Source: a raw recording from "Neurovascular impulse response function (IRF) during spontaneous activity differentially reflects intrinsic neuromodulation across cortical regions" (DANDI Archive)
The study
The authors use widefield imaging of dorsal cortex in awake, head-fixed mice to ask how spontaneous neuronal activity, haemoglobin changes and release of norepinephrine or acetylcholine relate, while tracking pupil, whisking and body movement as arousal measures.

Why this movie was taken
It is one of many resting-state recordings, not chosen for what it shows, and may be uneventful. Female Thy1-jRGECO1a mouse, windows over both hemispheres, anterior up (may be rotated or mirrored); no stimulus. Left: population neuronal calcium (jRGECO1a). Middle: acetylcholine (GRAB-ACh). Right: total haemoglobin (blood volume). All show the same field as change from each pixel's clip median; brighter is more. Black is outside the exposed cortex. Single cells are not resolved. The clip is 54 s of a longer 10 Hz recording, 0.3 s per frame; in the middle and right panels every second frame is interpolated. Fluorescence was corrected for haemoglobin absorption, but vessel artefacts can remain; motion and bleaching were not corrected. Pupil (median 27% of eye diameter) averages 34% at 6-8 s and otherwise 22-30%; whisking and body movement rise and fall throughout. Spatial scale not recorded.

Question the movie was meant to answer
How do spontaneous calcium, acetylcholine and blood volume vary across cortex and time, and are they related to each other and to arousal?

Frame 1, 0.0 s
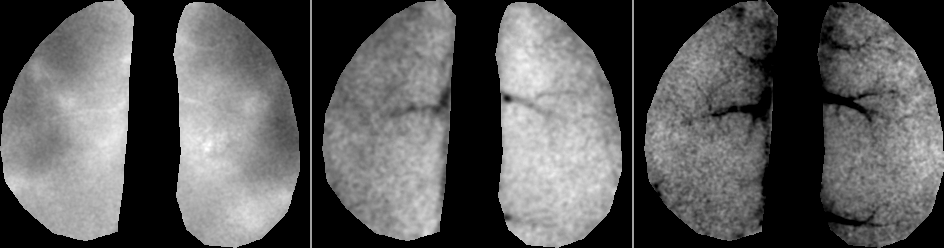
The dorsal cortex of an awake mouse is seen here through three linked signals. Thy1-jRGECO1a reports calcium mainly in excitatory pyramidal neurons, pooled over cell bodies and neuropil. GRAB-ACh reports extracellular acetylcholine, which in cortex comes largely from basal forebrain axons that become more active with arousal and movement. Total haemoglobin reports blood volume, set mostly by pial and penetrating arterioles; in other work, they dilate about a second after local neurons become active, and neuromodulators can also change their tone. With no stimulus, the recording asks how far these signals move together and follow arousal.

The animal is probably active now: whisking and body movement average two to three times their recording medians over the first two seconds. Calcium is high along the midline and posteriorly (3-5% above its median) and lower in anterior and lateral cortex, probably including somatosensory areas. The rough mirror symmetry fits hemispheres coupled through the callosum and shared subcortical input. Acetylcholine is more even across areas, though twice as high in the right hemisphere, and does not copy the calcium map. Blood volume is below its median in most tissue, especially medially, and lowest in large branching vessels that converge on the midline, probably veins. Those vessels are also low in the acetylcholine panel, as overcorrection for haemoglobin would produce. One frame cannot show coupling or delay.

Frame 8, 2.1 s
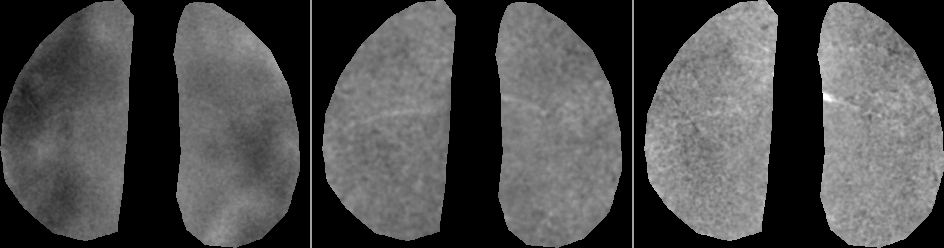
Cortical neurons pause, rebound and then quieten while the animal whisks at about twice its usual level. Calcium falls by 0.9 s, below median in left lateral cortex while a right lateral patch stays active, and returns almost to its starting level at 1.2 s, highest along the midline. A small focus appears in right lateral cortex at 1.5 s, probably a brief local population event in a sensory area. By 2.1 s calcium is below median in left anterolateral, lateral and posterior cortex but near median on the right, so pyramidal networks probably lost shared drive, with the left losing more.

Acetylcholine surges with the calcium rebound, to about 3.3% above its median at 1.2 s, broadly in anteromedial, central and medial cortex of both hemispheres. Cholinergic release with whisking is plausible. Tissue haemoglobin dips at the same time, though only to about its median, and vessel lines brighten where haemoglobin is low, so undercorrection probably adds something.

Pial vessels swing from low to high haemoglobin in 0.6 s and back in the next 0.6 s, too fast for repeated arteriolar dilation. This suggests heartbeat pulsation sampled too slowly, brain motion or a pressure change, so their low signal at the start need not mean lasting loss of blood. No delayed blood response is evident.

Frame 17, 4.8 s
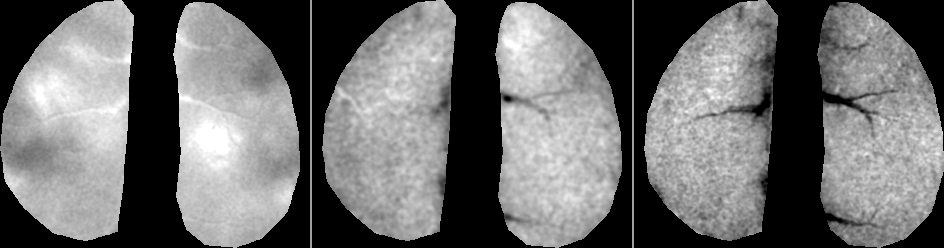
Cortex leaves its low-activity state in steps as the animal becomes more active; whisking averages its highest level of the clip, about twice its median, over 4-6 s. After a calcium low near 2.7 s, deepest on the left, pyramidal neurons activate in left lateral cortex by 3.0 s and along both lateral margins by 3.6 s. By 3.9 s activity is strong in medial cortex, nearly mirrored across hemispheres, suggesting shared callosal or subcortical drive. This could be spread or successive recruitment of areas. After a partial dip, calcium is high almost everywhere at 4.8 s, with different foci in left anterolateral and right medial cortex.

Acetylcholine falls until about 3.0-3.6 s, then rises broadly by 4.2 s, most in right anteromedial cortex. Tissue haemoglobin rises with it, so undercorrected blood absorption would have lowered rather than raised the signal, and basal forebrain release is plausible. Lateral and medial calcium precede this rise, so acetylcholine did not obviously start it.

Midline vessels abruptly show low haemoglobin at 4.8 s, with matching bright calcium-panel streaks, more likely from brain motion or a pressure change than constriction.

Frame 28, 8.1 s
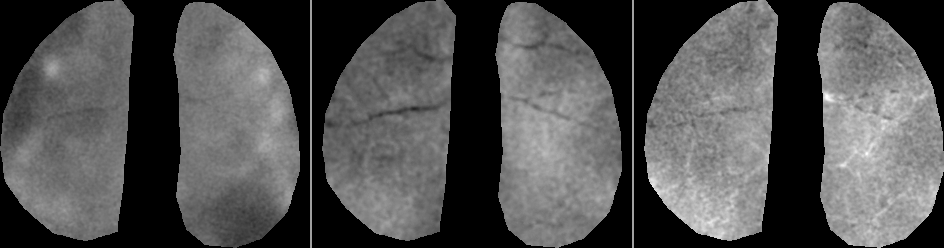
Arousal probably peaks here, and posterior cortex gives the first convincing blood response. Calcium peaks at about 5.1 s, high across posterior cortex through 5.4 s, and is strong in right medial cortex at 6.0 s. Posterior blood volume begins to rise by 5.4 s, first on the right, and is strongest near 6.6 s, when calcium has already fallen. This lag of somewhat over a second fits neurovascular coupling. Fine branching vessels there stay high in haemoglobin across several frames, unlike the flickering midline vessels, so they are probably dilated arterioles. Anterior blood volume falls meanwhile, so the response is regional.

Acetylcholine peaks broadly at about 5.4-6.0 s and begins to decline, although the pupil averages widest at 6-8 s. Brief basal forebrain release preceding slower pupil dilation is plausible, though blood correction may distort it.

A second burst follows at 7.2 s: pyramidal activity rebounds in central and medial cortex of both hemispheres, and acetylcholine rises again at the same time, most in medial and posterior cortex, so the two signals move together. Midline vessels lose haemoglobin signal then, so movement may add to the acetylcholine rise. By 8.1 s acetylcholine has fallen, lower on the left, and calcium drops to small, roughly mirrored lateral foci, probably sensory areas.

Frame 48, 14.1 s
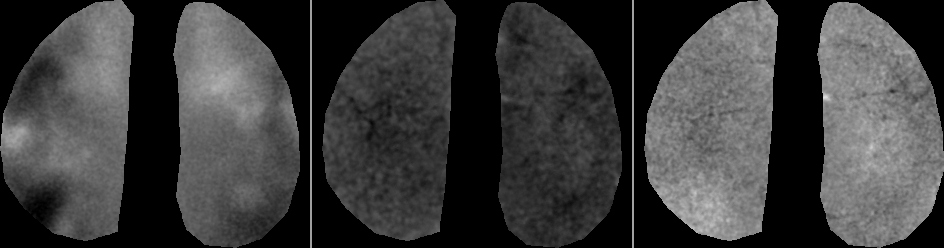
Cortex passes through a second active episode, then acetylcholine drains to its lowest level so far, probably as arousal wanes. At 9.0 s pyramidal activity is low in left anterolateral cortex and in posterolateral cortex on both sides, probably visual areas. By 10.2 s calcium is high almost everywhere and acetylcholine has risen, most in right anteromedial and medial cortex. Whisking over 10-12 s averages about twice its median and body movement over three times, so this episode accompanies movement. Midline vessels again show abruptly low haemoglobin, as at 4.8 s, so part of the acetylcholine rise may be artefact.

Posterior neurons are active at 11.1-12.3 s and quiet by 13.2 s, when left posterior blood volume is raised. That fits a delay of about a second, but blood volume there was already similarly high at 8-11 s and the right side shows little change, so this adds only weak support for neurovascular coupling.

Acetylcholine falls broadly by 14.1 s as movement subsides. Blood volume is slightly below its median then, and was lower still in the acetylcholine-rich frame at 7.2 s, so blood absorption alone is an unlikely cause. Calcium instead becomes patchy: anteromedial cortex and a left lateral focus stay active beside silent areas. Reduced cholinergic tone may permit such local fluctuations, but this is only correlation.

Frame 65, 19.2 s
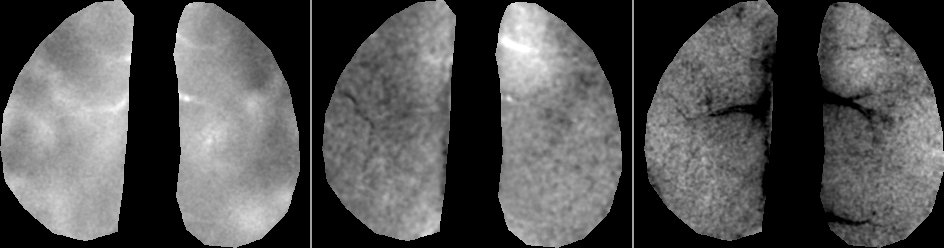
Cortex stays mostly in a low-acetylcholine, patchy state for about four seconds, then switches abruptly to widespread activity as the animal moves. A brief medial burst at 14.7 s, spreading posteriorly at 15.0 s, comes with a partial recovery of acetylcholine but no clear posterior blood response. Calcium then falls to a deep, mostly left-sided low at 16.2 s, in the period of least whisking. Lateral foci, probably somatosensory, are strongest on the left at 15.9 s and on the right at 17.4 s. At 18.0 s strong, mirrored anterolateral foci appear, probably frontal motor or orofacial cortex; by 18.6 s they have faded and lateral cortex is highly active on both sides, most on the left. Such large, slow swings resemble the synchronised activity of quiet wakefulness.

The acetylcholine signal rises locally over the anterolateral foci at 18.0 s while it is low elsewhere, which may be local release or optical crosstalk from calcium. Anterior blood volume is higher at 17.4-18.0 s, about a second after a brief anteromedial activation at 16.5 s, which weakly suggests delayed neurovascular coupling.

At 19.2 s calcium is high and more even, while acetylcholine rises most in right anteromedial cortex, as in earlier episodes; whisking and movement are again raised. Midline vessels lose haemoglobin signal, strengthening the link with movement. The broader acetylcholine rise may be release, but tissue haemoglobin also drops, so its size is uncertain.

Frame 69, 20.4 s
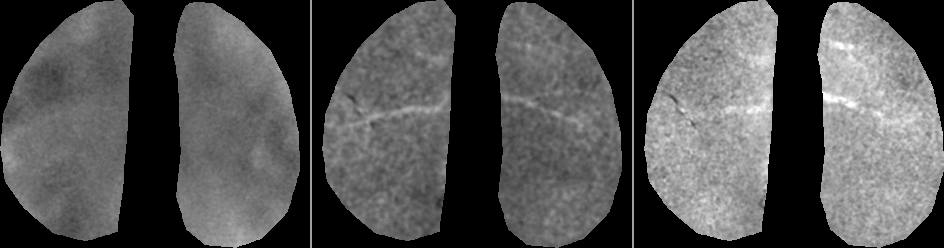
The widespread activity at 19.2 s does not last. Calcium declines smoothly through 19.5-19.8 s, still slightly above median almost everywhere, with mild lateral and posterolateral foci. Roughly mirrored medial foci are raised at 20.1 s, suggesting shared callosal or subcortical drive. By 20.4 s calcium has settled close to its median across both hemispheres and is more even than at any earlier point, so the burst ends in a calm, uniform state rather than in local silences. Whisking and body movement have fallen to low levels, while the pupil is slightly wider, as expected if it follows the preceding movement.

Total haemoglobin jumps almost everywhere by 19.8 s, most in right anteromedial cortex and in the midline vessels, then partly subsides. Such a fast swing from low to high in large vessels and tissue together favours movement or a pressure pulse over arteriolar dilation, although a hyperaemic contribution is possible.

The right anteromedial acetylcholine rise largely disappears by 20.4 s. It falls as haemoglobin climbs in the same patch, which is what undercorrected blood absorption would produce, so artefact probably contributes to both the rise and the fall. A brief release remains possible.

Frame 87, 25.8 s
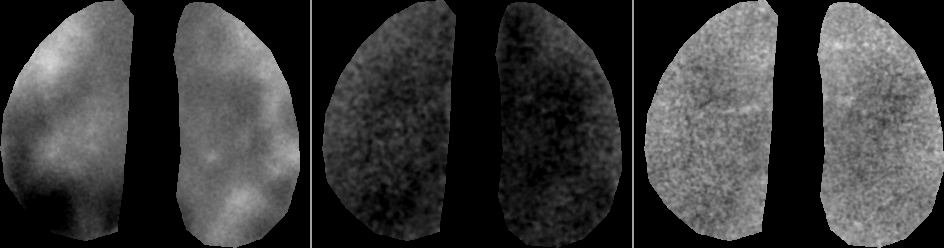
Cortex swings into a low-acetylcholine, patchy state, paired anterolateral areas give a clear neurovascular response, and a short aroused episode interrupts. Pyramidal activity collapses laterally on both sides by 21.0-21.3 s as acetylcholine falls. Strong, nearly mirrored anterolateral foci appear at 21.6 s and grow to 22.2 s, probably in frontal motor or orofacial cortex sharing callosal or thalamic drive, while left lateral neurons stay silent; they return briefly at 22.8 s. Blood volume there is already raised on the right at 22.2 s, is high on both sides by 22.8-23.4 s, when most other tissue was low or only recovering, and starts to even out at 24.0 s. This matched rise, delayed by roughly 0.6-1.5 s, supports local arteriolar dilation.

The acetylcholine signal also rises anterolaterally at 22.2-22.8 s, as over the same foci at 18.0 s. Local release is possible, but the overlap with calcium and then haemoglobin leaves optical crosstalk or imperfect blood correction plausible.

Calcium is broadly raised at 23.1 s, with posterior foci, and acetylcholine peaks at 23.4 s, most in right anteromedial cortex. Body movement averages about three times its median over 22-24 s, so this is probably another movement-linked episode. By 25.8 s acetylcholine is very low everywhere, with little movement, while left anterolateral neurons are active and left posterior cortex is silent.

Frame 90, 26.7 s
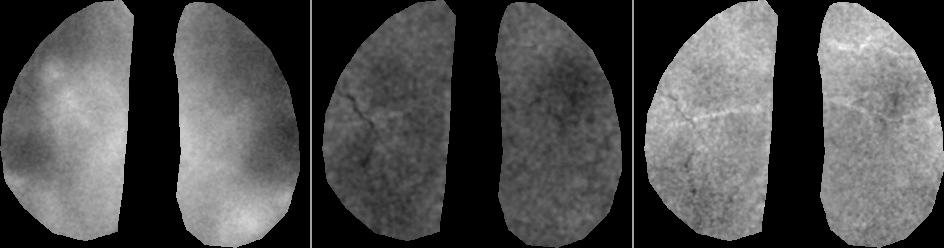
Left pyramidal areas switch on and off in quick succession, then broad, bilateral recruitment takes over. Calcium is high in left anterolateral cortex at 25.8 s, forms an arch through lateral cortex at 26.1 s, then narrows to an oblique band running from lateral toward central cortex at 26.4 s, with quieter neurons on either side. This might be read as a travelling wave, but lateral cortex had already been active at 25.2 s, before the anterolateral focus, the right lateral margin is active too, and both the anterolateral and lateral patterns have appeared before. Separate areas taking turns, driven by thalamic or cortical input, explain it at least as well, and 0.3 s sampling cannot separate them. Right posterior neurons fall silent at 26.1 s and recover within 0.3 s, too fast to depend on slow vascular changes.

By 26.7 s medial and posterior neurons are active on both sides, while lateral areas are quieter, suggesting shared drive, perhaps renewed arousal. Acetylcholine, still very low at 26.4 s, begins to rise broadly, but this frame is interpolated, so its onset cannot be ordered against calcium.

Anterior and transverse vessels gain haemoglobin signal progressively, compatible with dilation, but movement remains possible. The left vessel shadow in acetylcholine is probably residual blood artefact.

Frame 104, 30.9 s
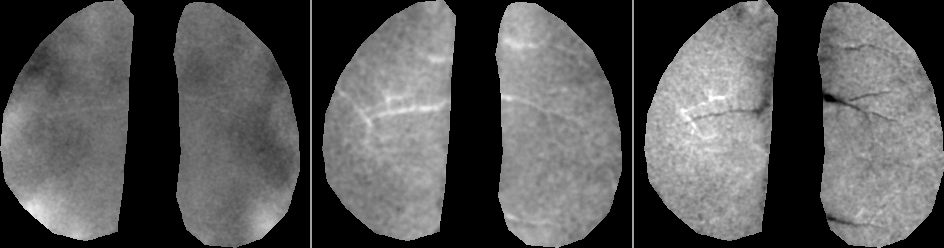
Left central cortex gives the clearest one-sided neurovascular response so far, and a broad burst then brings acetylcholine back. The activity of 26.7 s has faded by 27.3 s. At 28.8 s left central pyramidal neurons are strongly active beside silent lateral cortex, with much weaker activity on the right. Blood volume is then slightly low there; it is raised over the same left region by 30.0 s and highest at 30.6 s, and fine branching vessels there remain high in haemoglobin at 30.9 s. This delay of about 1.2-1.8 s suggests local arteriolar dilation, although haemoglobin also rises on the right at 30.6 s.

Acetylcholine rises by 27.0 s but is low again by 29.4 s, most on the right. At 30.0 s pyramidal neurons fire broadly across posterior and medial cortex of both hemispheres, and acetylcholine jumps in the same measured frame, most in right anteromedial and medial cortex. Whisking averages twice its median over 30-32 s, so movement-linked release is plausible. By 30.9 s acetylcholine remains high and calcium is more even, with paired posterolateral foci, probably visual areas.

The initial rise does not copy the left-sided blood map, but by 30.6 s left central cortex and its bright vessels stand out in both panels, as blood overcorrection would produce. Midline vessels lose haemoglobin signal, as in earlier episodes, while their acetylcholine lines brighten, the opposite error, so movement probably contributes.

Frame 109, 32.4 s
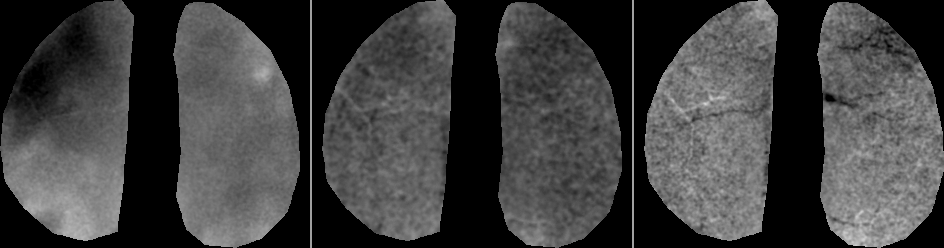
Cortex passes through another brief, widespread activation, then loses cholinergic tone while left anterolateral networks fall silent. Acetylcholine and calcium are both broadly raised at 31.2 s, in a period when whisking averages twice its median. Pyramidal activity then concentrates in roughly paired central and medial foci at 31.5 s, probably including sensorimotor areas, and is strongest in left posterior cortex at 31.8 s. Shared callosal or thalamic drive followed by recruitment of other areas could explain this sequence.

By 32.4 s left anterolateral calcium has collapsed within about 0.3 s, while the right side stays near its median with a small anterolateral focus. A one-sided loss favours a local network down state over withdrawal of global arousal; body movement is still high and the pupil is wider over 32-34 s.

Acetylcholine drops in both hemispheres to just below its median by 32.4 s, although tissue haemoglobin changes little after 31.8 s, so falling release or clearance is plausible. Midline vessels lose most haemoglobin signal at 31.2 s, the acetylcholine peak, and brighten in the acetylcholine panel, so movement or undercorrection may contribute. The central foci have not yet produced a clear blood-volume rise.

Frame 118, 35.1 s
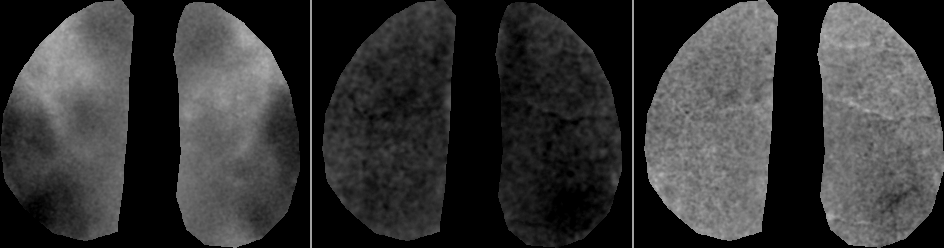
Cortex now enters a low-acetylcholine state in which local pyramidal networks switch rapidly between silence and activity. The left anterolateral silence lifts as medial neurons of both hemispheres rebound at 32.7 s, and calcium is fairly even at 33.6 s. Two left lateral patches fall quiet by 34.2 s, and at 34.5 s silence extends over most lateral, anterolateral and posterolateral cortex of the left hemisphere, while right lateral cortex stays active: a far larger one-sided loss. The left anterolateral patch remains silent at 34.8 s but is highly active 0.3 s later. By 35.1 s lateral and posterolateral neurons are silent on both sides while anterolateral areas are active, a near-mirrored pattern. In other work, coupling between the two barrel cortices runs through the callosum mainly during quiet wakefulness [PMC8253780], and whisking here is at its lowest over 34-36 s, so callosal coordination is plausible.

Acetylcholine partly recovers at 33.0 s, especially in the right hemisphere, so the loss at 32.4 s was not sustained; the clear decline follows 33.6 s, as whisking and body movement cease.

Right posterolateral calcium drops at 33.3 s and stays low, and blood volume is reduced there by 34.8 s, consistent with delayed neurovascular coupling after reduced activity. Acetylcholine is also lowest there, so imperfect blood correction may contribute locally, but hardly explains the cortex-wide fall.

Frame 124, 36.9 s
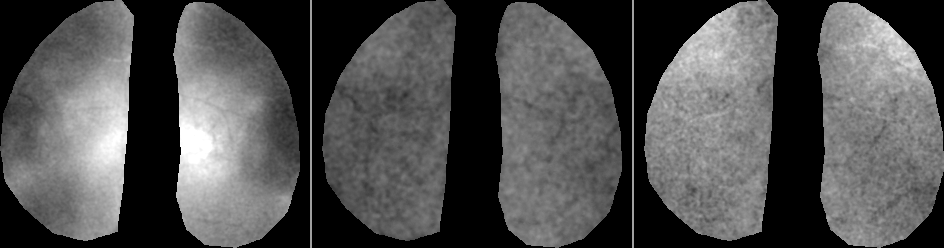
Local pyramidal networks keep alternating between silence and activity while acetylcholine stays low, until a synchronous burst recruits midline cortex. Lateral areas silent at 35.1 s become active on both sides at 35.4 s, probably in somatosensory cortex. Small paired anterolateral foci follow at 36.3 s beside deep right lateral silence, then lateral foci at 36.6 s. This mirrored but unequal switching suggests callosal or thalamic coordination of local up and down states. By 36.9 s calcium surges within 0.3 s around the midline of both hemispheres, probably in retrosplenial and adjacent medial cortex, while lateral neurons stay quieter.

Anterior blood volume rises on both sides from about 36.0 to 36.6 s, roughly a second after the broad anterolateral activity at 35.1 s, consistent with neurovascular coupling.

Acetylcholine recovers slightly by 36.6 s, then appears broadly higher at 36.9 s without copying the calcium focus. Renewed arousal is plausible, but that frame is interpolated, so release cannot be timed against the burst.

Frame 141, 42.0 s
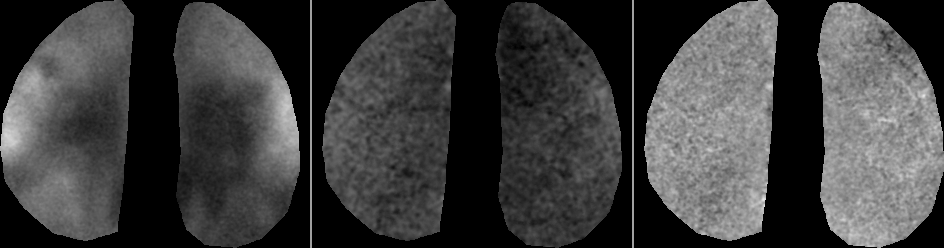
Cortex passes through two brief cholinergic episodes, then reverses its earlier pattern: midline networks fall silent while lateral ones activate. The midline burst of 36.9 s spreads posteriorly at 37.2 s, when acetylcholine is clearly raised, most in the right hemisphere, and is over by 37.8 s. Blood volume is by then higher across most tissue, and by 38.4-38.7 s it is highest posteriorly, having shifted from anterior cortex. A delayed response to the burst is plausible, but the rise is too widespread to match its focus.

At 39.3 s a second burst recruits medial cortex of both hemispheres, nearly as strong and as mirrored as the one at 36.9 s, with lateral cortex quieter. Acetylcholine, near its median at 39.0 s, peaks at 39.6 s as this activity fades, most on the right; body movement averages about three times its median over 38-40 s. Midline vessels lose haemoglobin signal and regain it by 40.2 s, again suggesting movement and possibly inflating the peak.

By 42.0 s acetylcholine is low again, most clearly in right anteromedial cortex. Haemoglobin is only at its median, and was well above it at 37.8 s with much more acetylcholine signal, so declining release is more likely than blood absorption. Strong mirrored lateral activity, probably somatosensory, beside medial silence again pairs low cholinergic tone with large regional swings.

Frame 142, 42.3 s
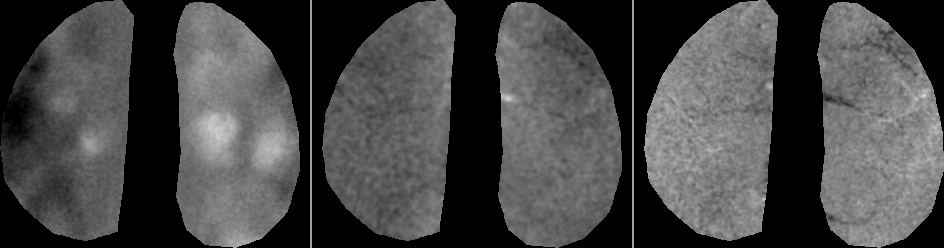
Lateral pyramidal networks that were active together 0.3 s ago now part ways. Left lateral neurons fall from high calcium to one of the deepest silences in the field, while right lateral cortex keeps a smaller focus. A sudden local down state fits this one-sided collapse better than withdrawal of a global drive.

Medial silence ends at the same time. A strong right central focus appears, with a weaker partner at roughly the mirrored site on the left, perhaps in sensorimotor or parietal cortex. Callosal or shared thalamic input could recruit both sides, with the left responding less because its networks are less excitable.

Acetylcholine begins to lift broadly, more on the right, without copying the calcium foci. Renewed release is plausible, but this frame is interpolated, so its onset cannot be ordered against calcium. Midline vessels lose haemoglobin signal while one brightens in the acetylcholine panel, so movement or imperfect correction probably contributes. Tissue blood volume shows no matching response yet, as expected this early.

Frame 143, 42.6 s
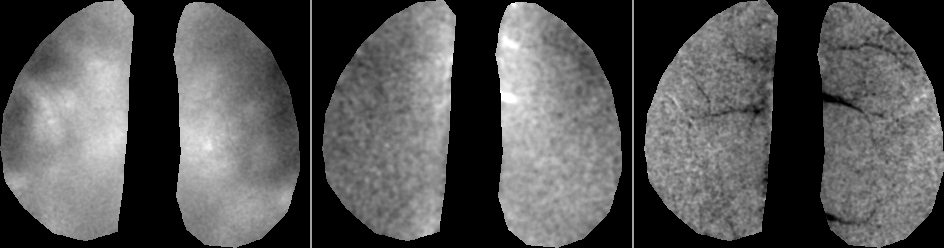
Cortex moves from split, local activity into broad activation, probably at the onset of another movement or arousal episode. Within 0.3 s, left lateral pyramidal neurons largely recover from their silence, with a patch of high calcium just medial to it, and medial and posterior activity rises on both sides. The right central focus merges into this wider activity while the right lateral focus disappears, leaving lateral cortex quieter in both hemispheres. The left down state was therefore very brief, and a shared thalamic or neuromodulatory drive probably overrode the local differences.

Acetylcholine is now clearly raised, most in right anteromedial and medial cortex, and this frame is measured, so the lift at 42.3 s may only reflect interpolation toward it. Basal forebrain release is plausible, but tissue haemoglobin drops simultaneously, midline vessels darken and matching spots brighten in the acetylcholine panel. Less blood absorbs less light, so movement or undercorrection for blood probably enlarges the rise. The haemoglobin drop is too immediate and widespread to be a delayed neurovascular response to the 42.3 s foci.

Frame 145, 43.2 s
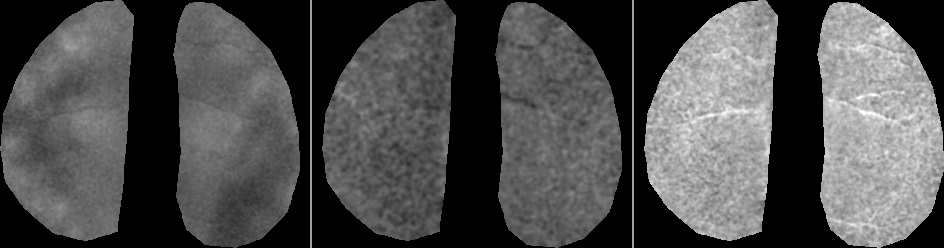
The broad activation of 42.6 s collapses within 0.3 s, so it was a short burst rather than the start of a sustained active state. By 42.9 s pyramidal activity is back near its median over most cortex, left lateral neurons are quiet again, and small, roughly paired anterolateral foci and weak medial activity persist. By 43.2 s calcium is nearly even; the clearest local silence is in right posterolateral cortex. Shared drive probably lapsed, leaving local networks to quieten at different times.

Acetylcholine signal falls from high to about its median in both hemispheres by 43.2 s as haemoglobin jumps almost everywhere. Clearance may contribute, but this opposed, cortex-wide swing makes movement or undercorrection for blood a likely part of both the rise and the fall. Large vessels switch from low to high haemoglobin in 0.6 s, and one anterior vessel shows adjacent high and low edges, pointing to brain displacement. Some hyperaemia after the burst is possible, but the rise does not match its foci.

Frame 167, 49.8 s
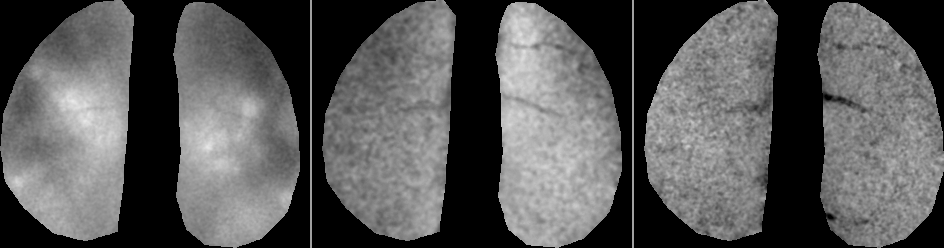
Cortex passes through low cholinergic tone, where local pyramidal networks alternate, and several brief bursts. Lateral areas, probably somatosensory, are active on both sides at 44.4 s, more on the right, and silent by 45.3 s, when medial and anterolateral neurons take over. At 47.1 s pyramidal activity surges in medial and central cortex, twice as strongly over the left hemisphere as the right, and acetylcholine rises by 47.4 s, most in right anteromedial cortex. Lateral foci return on both sides at 47.7 s. At 48.6 s left anterolateral to central neurons fall deeply silent beside an active lateral patch, while the right is weakly reduced; by 48.9-49.2 s the right anterolateral area is silent too, so the second side follows rather than escapes. A mirrored medial burst at 49.5 s ends this, and by 49.8 s left central cortex is among the most active, with a partner on the right.

Blood volume rises from low to slightly high between 45.6 and 46.2 s and has subsided by 46.8 s, with midline vessels swinging strongly, so movement or pressure is more likely than a delayed response to the medial activation.

Acetylcholine is very low at 45.0 s, flickers up at 45.6 s, dips again, and is high at 49.8 s, most in right anteromedial cortex. Release with renewed arousal is plausible, but midline vessels darken then, so movement may contribute.

